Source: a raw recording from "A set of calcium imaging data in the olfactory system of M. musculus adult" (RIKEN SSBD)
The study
In vivo two-photon GCaMP imaging at several levels of the adult mouse olfactory system, comparing activity during nasal airflow (natural breathing, artificial sniffing or continuous flow) and during odors at several dilutions.

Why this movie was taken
It is one trial of a series pairing two odors (acetophenone, guaiacol) with periodic or continuous airflow. Here the labels suggest acetophenone 1:100 with continuous airflow; the odor itself may be pulsed. The signal is inferred to come from mitral/tufted cell dendrites in glomeruli; the GCaMP variant is not recorded. Both panels show the same 509 x 24 µm strip, 0.66 µm per pixel. Top: fluorescence (gray). Bottom: blurred dF/F against the mean of 47-52 s; black no change, red +30%, yellow +80%, white +150% or more, blue -25%, cyan -50%. Frames are 0.106 s apart, each the mean of 3 scans, covering 47.0-68.8 s of a 76 s recording. Odor onset is not recorded; about 54 s is inferred from other trials sampled in the series. Motion and bleaching are uncorrected, so tissue shifts can mimic signal changes.

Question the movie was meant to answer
Does fluorescence along the strip change around the presumed odor period under continuous airflow, and if so where, when and in which direction?

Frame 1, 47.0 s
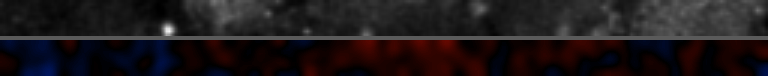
The strip crosses the glomerular layer of the olfactory bulb, where the axons of sensory neurons sharing one odorant receptor converge on the dendritic tufts of mitral and tufted cells. Odor binding in the nose drives these axons to release glutamate. The principal cells depolarize and calcium enters their dendrites, which GCaMP reports as brighter fluorescence, while periglomerular and other interneurons can hold the response down. Breathing normally delivers odor in pulses, and in other work airflow alone also excites some sensory neurons mechanically. Steady flow should remove that airflow rhythm, so the trial probes how glomeruli handle an odor, apparently acetophenone, without sniff-like airflow, although the odor itself may still arrive in pulses.

At present the dendrites appear to be at rest, well before the presumed odor. Resting GCaMP fluorescence outlines broad, mottled patches of neuropil that are probably glomerular tufts, separated by dimmer tissue, and one compact bright spot about 8 µm across, perhaps a cell body or a thick dendrite cut across. Calcium departs only weakly from baseline, slightly up in the middle of the strip and slightly down in the dim tissue beyond the bright spot. This frame lies inside the baseline window, so such patches probably reflect spontaneous activity, noise or small tissue shifts.

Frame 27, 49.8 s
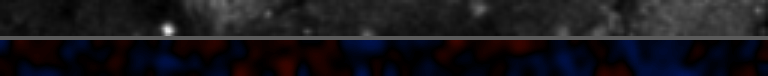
The glomerular layer has not settled into any lasting change, but its presumed glomeruli flicker at rest. In the mottled tuft beside the compact bright spot, calcium rises about 10% at 47.3 s, falls to about -8% at 48.2 s, rises again to 5% at 48.8 s, dips to -8% at 49.3 s and is near baseline now. These swings are small but fill the tuft together. The far tuft is just as restless, swinging from about -8% to +8% between 48.5 and 48.7 s. The tissue just before the far tuft is up about 6% at 48.2 s, when the mottled tuft is lowest, and the middle of the strip dips with the mottled tuft at 49.3 s.

Partly independent timing favours local activity over a simple brightness change across the whole field. The dendrites of each glomerulus probably share brief bursts of spontaneous input, which GCaMP reports as joint rises and decays; flow-driven input is another possibility, though no steady rhythm is apparent. The bright spot holds its place, arguing against a large sideways shift, though small focus changes could contribute. This variability is the background any odor response must exceed.

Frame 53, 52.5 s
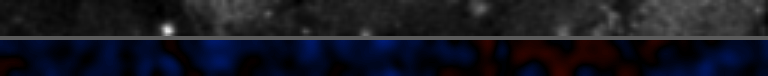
The glomerular layer is still fluctuating around rest, with no lasting response before the presumed odor. The mottled tuft beside the compact bright spot is slightly low at 50.2 s, rises about 4% at 50.5-50.7 s, then stays 3-7% below baseline for most of the time from 51.6 s to now. The large tuft at the far end keeps different time: it is up about 4% at 50.2 s while the first tuft is low, slightly down at 50.7 s, and at its lowest, about -10%, at 52.2 s. The tissue just before the far tuft has its own brief lift of about 7% at 50.8-50.9 s, joined weakly by the middle.

Each presumed glomerulus receives axons from its own receptor type, so separate spontaneous input could make their dendrites rise and fall partly independently. The present shallow dip could be calcium decaying between bursts or weak interneuron inhibition. However, it extends across much of the strip and is no deeper than earlier swings, so a small focus change or noise explains it equally well.

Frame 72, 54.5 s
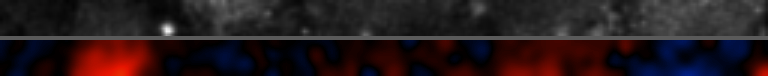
Odor-driven input has probably just reached one glomerulus. Between 54.4 and 54.5 s, calcium jumps from baseline by about 20%, locally 30%, in a patch roughly 50 µm wide, on the side of the compact bright spot away from the mottled tuft. The first note treated this dim tissue as lying between glomeruli, but its sharply bounded, joint brightening suggests a glomerulus whose dendrites were nearly silent at rest.

Sensory axons sharing a receptor probably released glutamate together here, depolarizing the whole tuft and opening calcium entry routes such as NMDA receptors and voltage-gated channels. The neighbouring bright spot stays put and the mottled tuft remains near or slightly below baseline, so a field-wide shift is unlikely.

A weaker rise, about 8%, fills the tissue before the far tuft, and another appears at the strip's far edge. The former is less certain, because at 53.2 s the same tissue flashed alone by nearly 20% and decayed within about 0.3 s. That is the largest event so far before the odor and probably a burst of spontaneous input shared by one glomerulus. The far tuft switches from slightly raised to slightly low, within its earlier range. Onset fits the presumed odor time, but persistence is untested.

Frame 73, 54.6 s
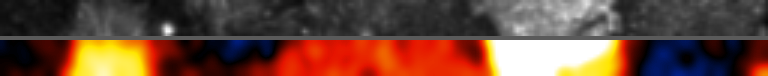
The odor response is now spreading across several glomeruli at once. In about 0.1 s, dendritic calcium in the tissue before the far tuft climbs from a faint rise to more than 150% above baseline, filling a sharply edged patch about 90 µm wide. The weak rise I called uncertain was therefore probably the start of this response. The first responder, beyond the bright spot, jumps from about 20% to more than 90%, and the middle of the strip joins at about 30-40%.

Near-synchronous glutamate release from sensory axons probably drives this, with stronger input, and perhaps dendritic spiking, in the brightest tuft. The mottled tuft and the far tuft stay close to baseline, although the far tuft borders the strongest responder. That selectivity fits receptor-specific input and argues against a tissue shift or widespread scattered light. The far tuft's slightly low value does not exceed earlier swings, so inhibition is unproven.

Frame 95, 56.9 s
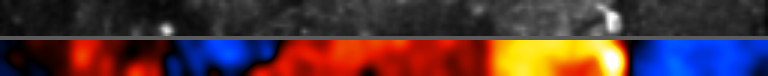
The glomerular layer turns a shared odor onset into a regular train of responses, about one every 0.6 s. After the first surge, dendritic calcium in the strongest tuft repeatedly falls and rebounds above 150%, with troughs at 55.1, 55.8, 56.3 and 56.9 s that deepen from about 120% to about 75%. The first responder peaks near 120% at 54.7 s, and the middle passes 150% by 54.9 s, revealing dendrite-like strands. Both then follow the same beat about 0.1 s behind the strongest tuft while shrinking to peaks near 55% by 56.1-56.2 s. Sensory axons probably release glutamate in packets; receptor adaptation, synaptic depression or feedback inhibition could shape the decline.

At the strongest tuft's edge, a compact structure about 10 µm wide with a process flashes with the first pulse, dims by 55.1 s, then brightens with the second and stays bright between pulses. It is probably a juxtaglomerular cell, such as an external tufted or periglomerular cell; in other work most odor-driven cells of this kind lie within 20 µm of their glomerulus (PMC3578271).

The far tuft, however, sinks to about -17% at 55.0 s and -20 to -25% from 55.7 s. The mottled tuft first rises about 20% at 54.9 s, then swings between slightly above baseline and about -15%. Interneuron inhibition or lost tonic input could do this. The bright spot has drifted by just under 1 µm, so a focus change may contribute.

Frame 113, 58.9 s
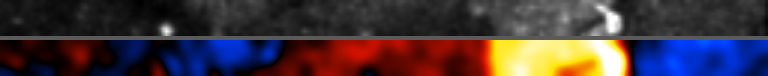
The glomeruli keep responding once per 0.6 s, riding on separate slower trends. Calcium peaks at 57.3, 57.9 and 58.5 s. The strongest tuft swings from about 60-70% to above 150%, the first responder and middle rise with it about 0.1 s later, and the mottled tuft lifts from about -13% to about 10% above baseline. The beat was absent before the odor and returns at nearly the same recording times in a repeat of this trial. It therefore probably reflects timed pulses of odor rather than free-running breathing; in anesthetized rats, continuous clean airflow imposed no slow rhythm on the bulb (PMC3027679). The unequal sizes argue against a simple whole-field brightness change.

Beneath this rhythm, the first responder's peaks shrink from about 45% to 20% and its calcium returns to baseline between pulses by 58.9 s, probably through receptor adaptation, synaptic depression or inhibition. The strongest tuft adapts less: its troughs slip from about 75% to 60%, while its peaks still pass the display ceiling. Its neighbouring bright cell stays high, dipping only partly at each trough. The far tuft remains about 12-25% below baseline, consistent with sustained suppression, though a small focus change is not excluded.

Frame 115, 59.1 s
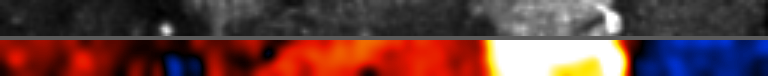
The glomeruli are entering another shared input cycle, about 0.6 s after the 58.5 s peak, so the regular rhythm persists. The strongest tuft leads: its dendritic calcium climbs from roughly 100% to above 150% across most of its width by 59.0 s. The middle begins rising then and reaches about 30-45% at 59.1 s. The first responder and the mottled tuft mostly wait until 59.1 s. The first responder's outer flank climbs to about 25-30% while the rest gains only about 10%, and the mottled tuft goes from below baseline to about 10% above it.

Sensory axons probably deliver a fresh glutamate pulse, with receptor sensitivity and local inhibition setting its effect in each glomerulus. The roughly 0.1 s lag could reflect weaker or slower input, though larger responses are also detected sooner. This staggering makes a single focus shift less likely as the sole cause.

The far tuft lifts only from about -20% to about -12%, so its apparent suppression outlasts the excitatory pulse.

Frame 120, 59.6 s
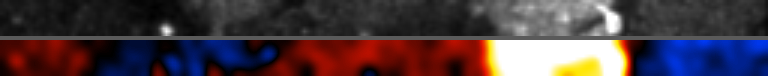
The glomeruli complete one input cycle and begin another, but not in unison. The strongest tuft falls from above 150% to about 65% by 59.4 s, then rebounds to near or above 150% at 59.5 s, before the rest. The middle peaks at 59.2 s, near 50% overall and 80% in places, its strongest pulse since 56.2 s, and is still sinking to about 15% as the strongest tuft rises again. The first responder is back at or just below baseline by 59.4 s and has not clearly recovered, while the mottled tuft drops to about -8% and stays low.

Each pulse of sensory input thus probably reaches threshold first in the strongest tuft and recruits the middle 0.1-0.2 s later, perhaps through weaker drive or slower integration. The middle's revival shows that its earlier shrinkage was not a steady one-way adaptation. Opposite directions at the same moment weigh against one focus shift explaining both.

The core of the neighbouring bright cell stays above 150% through the trough, consistent with slow calcium clearance or sustained firing. The far tuft returns to about -20% before lifting slightly to -14%, so its apparent suppression persists.

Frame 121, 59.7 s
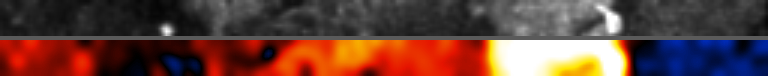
The same input cycle now reaches the slower glomeruli, repeating the order of the previous cycle. Within about 0.1 s, dendritic calcium in the middle climbs from about 15% to 30-55% above baseline. Of the first responder, only the outer flank rises, to about 25%, with the dim tissue beyond it; most of that glomerulus stays near baseline, so it is now largely unresponsive to the pulses. The strongest tuft, which rebounded at 59.5 s, is already past its rise: most of it stays near or above 150%, while its less active corner slips slightly. The mottled tuft swings to about 13% above baseline, so its dip was only the trough between pulses.

A second delayed recruitment of the middle makes the lag less likely to be noise. Its sensory axons probably deliver weaker or later glutamate release, or its dendrites take longer to reach a detectable calcium rise; the frames cannot separate these.

The far tuft also becomes slightly less negative, about -10%, but does not join the excitation. Because every region except the strongest tuft shifts upward together, a small focus or scattered-light contribution remains possible.

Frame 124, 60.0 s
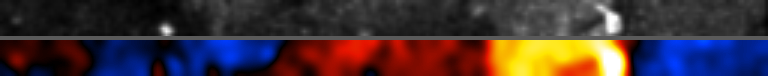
The glomeruli are leaving this input cycle in the same staggered order in which they joined it. Dendritic calcium in the strongest tuft falls at once, from near or above 150% to about 55-60% by 59.9 s. The middle still gains locally, to near 80% at 59.8 s, before sinking to about 17%; the first responder decays to slightly below baseline. Glutamate release has probably paused between odor pulses, leaving calcium extrusion and feedback inhibition to lower the signal.

The mottled tuft slides from slightly above baseline to about -13%, locally -20% or lower, one of its deeper dips. Interneuron inhibition between pulses could produce this, but the far tuft also sinks to about -17%, so some focus change may contribute. Unequal, offset declines argue against focus alone.

The neighbouring bright cell's core stays near or above 150%, as in earlier troughs. The strongest tuft edges up to about 75% at 60.0 s while the others still fall, probably the next pulse beginning on the 0.6 s beat.

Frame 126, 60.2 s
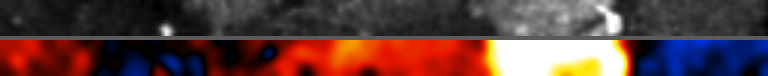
The glomeruli receive another pulse of sensory input, about 0.6 s after the last, so the small rise at 60.0 s was its beginning. Dendritic calcium in the strongest tuft jumps from about 75% to near 150% across most of its width within about 0.1 s. The middle starts upward in that same step, but only from about 17% to 25%, and reaches about 30% overall by 60.2 s, so its lag may be a slower climb rather than a fixed delay. Only the first responder's outer flank responds, reaching about 17% at 60.2 s while the rest stays at baseline. The mottled tuft returns from its dip to about 5% above baseline.

The strongest tuft's less active corner again lags, at roughly 80-100%, beside a dark wedge next to the bright cell. A vessel, or a cell body without sensor, may leave fewer responding dendrites there.

The far tuft becomes only slightly less negative, from about -17% to -11%. Its repeated small lift with each pulse could be weak excitation against suppression, but scattered light or focus change would look similar.

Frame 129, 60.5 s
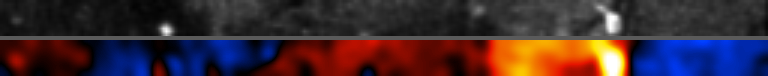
The glomeruli are coming off this input pulse, with the strongest tuft falling first while its neighbours still hold. Its dendritic calcium begins to drop at 60.3 s and reaches about 50% by 60.5 s. The middle peaks at 60.3 s, near 40% overall and 60% locally, then sinks to about 15%. The first responder's outer flank falls from about 20% to baseline, and its larger part reaches about -10%. Glutamate release has probably paused between pulses, so calcium extrusion and perhaps interneuron inhibition take over.

The strongest tuft's troughs continue to deepen, from about 65% at 59.4 s to 55% at 59.9 s and 50% now. Its dF/F peaks reach the display ceiling, but in raw fluorescence the latest peak is roughly 40% smaller than the first. Adaptation or synaptic depression is therefore probably eroding this response too, only more slowly than in the first responder. The neighbouring bright cell keeps a core above 150%, lagging behind this decline.

The mottled tuft falls from about 17% above baseline to -8%, and the far tuft deepens from about -8% to -18%. Their joint descent fits inhibition between pulses, but a small focus shift remains possible.

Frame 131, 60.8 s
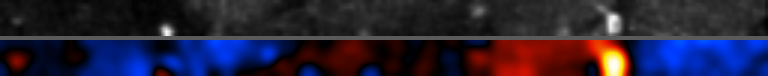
The glomeruli appear to have lost their next input pulse, after ten in about 6 s. The strongest tuft should have rebounded by about 60.7-60.8 s on the 0.6 s rhythm, but its dendritic calcium keeps falling, from about 50% to 25-30% and then 15%, well below its earlier troughs. The middle sinks to within about 5% of baseline, and the first responder goes about 10-15% below it.

Sensory axons have probably stopped releasing enough glutamate to renew the response, leaving calcium extrusion to empty the dendrites. The beat was too regular for a late pulse to be likely, so the odor has probably ended. The fast, continuous fall suggests the elevated troughs in this tuft depended on repeated input.

The neighbouring bright cell keeps a core near or above 150%, but that core shrinks and its process dims, so its decay may now be starting. The mottled and far tufts stay near -15 to -20%: suppression, if real, outlasts the excitation so far.

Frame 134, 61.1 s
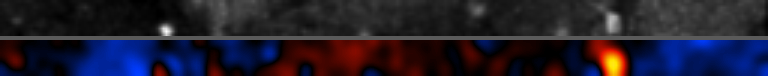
The odor-driven excitation has nearly drained from the glomeruli. Dendritic calcium in the strongest tuft slips from about 15-25% to a patchy, near-baseline level by 61.1 s, quickly at first and then slowly. With glutamate release probably stopped, calcium extrusion and GCaMP's own decay would leave this tapering tail. The first responder sits about 15-20% below baseline, an undershoot that could reflect inhibition, although its dim resting signal makes the percentage uncertain.

The neighbouring bright cell now joins the decline: its core falls steadily from above 150% to roughly 80-100%, confirming slower clearance or later cessation of firing than in the tuft.

At 61.1 s the middle lifts from slightly below baseline to about 10%, and the mottled tuft rises from about -15% to near baseline. The strongest tuft, which usually led or joined each pulse, does not rise. This could be airflow or breathing input without odor, but one small step may be noise or focus change. The far tuft recovers only slightly, to about -15%.

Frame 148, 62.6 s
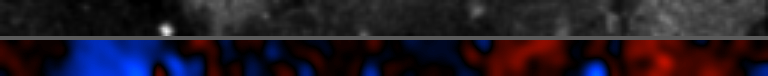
The far tuft has escaped its long suppression and rebounded. Its dendritic calcium climbs from about -11% to just above baseline in about 0.1 s at 61.2 s, reaches about 15% by 61.5 s, sags to about 4% at 61.8 s and then holds near 10%. Interneurons driven by the odor-activated glomeruli probably stopped inhibiting it, or its tonic input returned with an overshoot. In other work, suppressed mitral/tufted calcium nearly always came with reduced glutamate input, which favours the second (PMC8059884). This release, soon after neighbouring excitation ended, strengthens the case for real suppression, although refocusing could contribute.

The bright cell at the strongest tuft's edge empties of calcium, from about 60% at 61.1 s, higher at its core, to 20% by 61.6 s and then gradually to baseline by 62.6 s, so its firing has probably ceased too. The middle's lift peaks weakly, near 10%, at 61.2 s and vanishes by 61.6 s, so it started no renewed response. The first responder remains about 20% low, making its undershoot persistent; inhibition or reduced tonic input could hold it there. The strongest tuft lifts to about 7%, locally 15%, at 62.5-62.6 s, too briefly yet to call renewed input.

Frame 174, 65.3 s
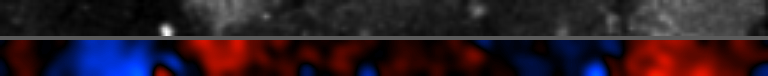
The glomerular layer has settled into a post-odor state that differs from its baseline. The far tuft holds its rebound, growing from about 10% to 15-20%, so its release was no brief overshoot; restored tonic input or lifted inhibition could sustain it. The first responder stays about 20% low for the whole interval, so its undershoot now outlasts the evoked calcium decay, perhaps through prolonged inhibition or reduced sensory input after adaptation.

Small restless activity returns elsewhere. The mottled tuft flickers upward to about 12% at 63.5 s, relaxes, rises again around 64.5 s and reaches about 16% at 65.3 s. The strongest tuft, near 7% until 63.5 s, relaxes and then lifts alone to about 12% at 64.5-64.7 s, briefly joined by the middle, before slipping just below baseline. This resembles the partly independent flicker before the odor, though airflow input is possible.

Paired gain and loss beside the bright spot show a lasting sideways tissue shift of about 1 µm. Such a shift is too small to empty a glomerulus 50 µm wide, and the same undershoot follows acetophenone in a steadier trial, so the first responder's change is probably biological. The far tuft's gain is smaller in that steadier trial, so part of it may be a focus change.

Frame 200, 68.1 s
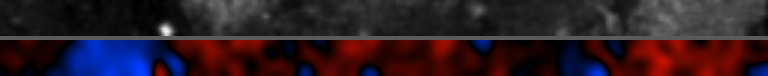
The glomerular layer holds its post-odor state, with no new odor-like response. The first responder stays about 18-20% below baseline and the far tuft about 13-23% above it, now for several seconds. Such steadiness fits a lasting change in tonic input or inhibition. The paired gain and loss beside the bright spot and several small fixed dips elsewhere also persist, and these edge effects are what a small permanent tissue shift would leave; it could contribute to the far tuft's gain, but does not readily explain a uniform loss across the first responder.

Weak local activity continues. The mottled tuft's rise falls from about 15% to 4% by 65.7 s, so it was a passing burst, and the middle rises to about 12% at 65.5 s as that burst fades, then returns close to baseline by 66.1 s. The strongest tuft drifts from about -4% at 66.3 s to 8% by 67.0 s, repeats that at 67.4-67.5 s, and is back at baseline by 67.8-68.1 s while the middle lifts again to about 8%. These offset flickers recall the partly independent timing before the odor. The dendrites have probably returned to rest, with spontaneous or airflow-driven input behind the small changes.

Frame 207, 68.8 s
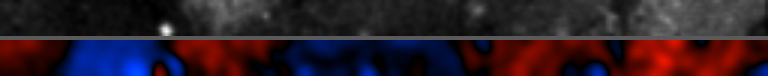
The strongest tuft has another small, brief burst of activity, about the size of its lift at 64.5-64.7 s. After dipping slightly below baseline at 68.3 s, its dendritic calcium rises to about 10% by 68.6 s, peaks near 13%, locally over 20%, at 68.7 s and is already falling at 68.8 s. A short glutamate release, spontaneous or airflow-driven, could do this; residual odor is less likely some eight seconds after the last pulse.

The mottled tuft recovers from a small dip at 68.4 s, but the middle moves the opposite way, from baseline to about -4%, which argues against a field-wide brightness change. The middle's loss is too shallow to show inhibition.

The first responder stays about 16-17% low and the far tuft about 15% high to the end of the movie. The evoked excitation was therefore transient and glomerulus-specific. Of the lasting offsets, the first responder's loss is probably a real change in tonic activity, whereas part of the far tuft's gain could still be a focus change.

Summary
Sensory axons that share an odorant receptor drive the mitral and tufted dendrites of one glomerulus, and GCaMP reports the calcium that enters. From 47 to 54 s the presumed glomeruli flickered weakly and partly independently; the largest event was a flash of nearly 20% in the later strongest tuft at 53.2 s. From 54.5 s calcium rose in three regions: the first responder beyond the bright spot, the middle, and the strongest tuft, which passed 150% above baseline by 54.6 s. The far tuft instead sank to -20 to -25% by 55.7 s. The mottled tuft rose about 20% once, then swung about baseline.

From the first surge the responses pulsed every 0.6 s, ten times, probably through repeated glutamate release. The strongest tuft led and the others followed by about 0.1 s. The first responder adapted to baseline by about 59 s, the middle adapted early but partly revived at 59.2 s, and the strongest tuft adapted least. The pulse expected near 60.8 s failed, and excitation drained by about 61.1 s. A bright cell-like structure at the strongest tuft's edge cleared later, by 62.6 s. The far tuft then rebounded to about 10-20%, and the first responder stayed nearly 20% low. Only small, local fluctuations followed.

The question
Largely answered. Fluorescence clearly changes around the presumed odor period. Excitation begins at 54.5-54.6 s, lasts about 6 s as ten pulses, and is nearly gone at 61.1 s. The strongest tuft rises most, the middle and first responder less, and the far tuft falls. Sharp borders, opposite directions and staggered timing make a tissue shift unlikely as the main cause of the increases, and a repeat trial reproduces the pattern. The tissue does drift about 1 µm sideways. The first responder's lasting loss is still probably real, because it also follows acetophenone in a trial with almost no drift and is absent after guaiacol. The far tuft's fall also recurs across trials, but its later gain is less secure. Without recorded odor timing or a no-odor trial, attribution to acetophenone, or to continuous flow, remains inferred.

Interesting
1. The responding glomeruli pulse every 0.6 s despite apparently continuous flow. The beat is absent before the odor, stops with the response, and falls at nearly the same recording times in a repeat trial. Timed odor pulses therefore explain it better than free breathing or a circuit rhythm; in anesthetized rats, continuous clean airflow imposed no slow rhythm (PMC3027679). I am confident of the rhythm, and moderately of an external clock. Recording odor concentration, airflow and respiration alongside calcium would test it.

2. The far tuft falls beside the strongest responder and rebounds soon after excitation ends (about 61.2 s). This could be lateral inhibition through interneurons, or lost tonic input; in other work suppressed mitral/tufted calcium nearly always came with reduced glutamate (PMC8059884). Confidence is fairly high for suppression and low for mechanism. A calcium-insensitive second fluorophore would control for focus; imaging glutamate with calcium and silencing interneurons would separate the mechanisms.

3. The first responder ends nearly 20% below its starting level for at least 7 s, yet starts at its usual level in the other trials. Adapted sensory neurons may release less tonic glutamate, or inhibition may persist. The loss is fairly certain, its cause is a guess. Imaging the sensory axons after odor, with and without GABA receptor block, would test this.

4. The bright cell-like structure keeps a core above 150% through most of the tuft's troughs and decays later. It may be an external tufted or periglomerular cell with sustained firing or slow calcium clearance. The slower decay is fairly certain; identity is a guess. Targeted recording with simultaneous imaging and morphological filling would test this.

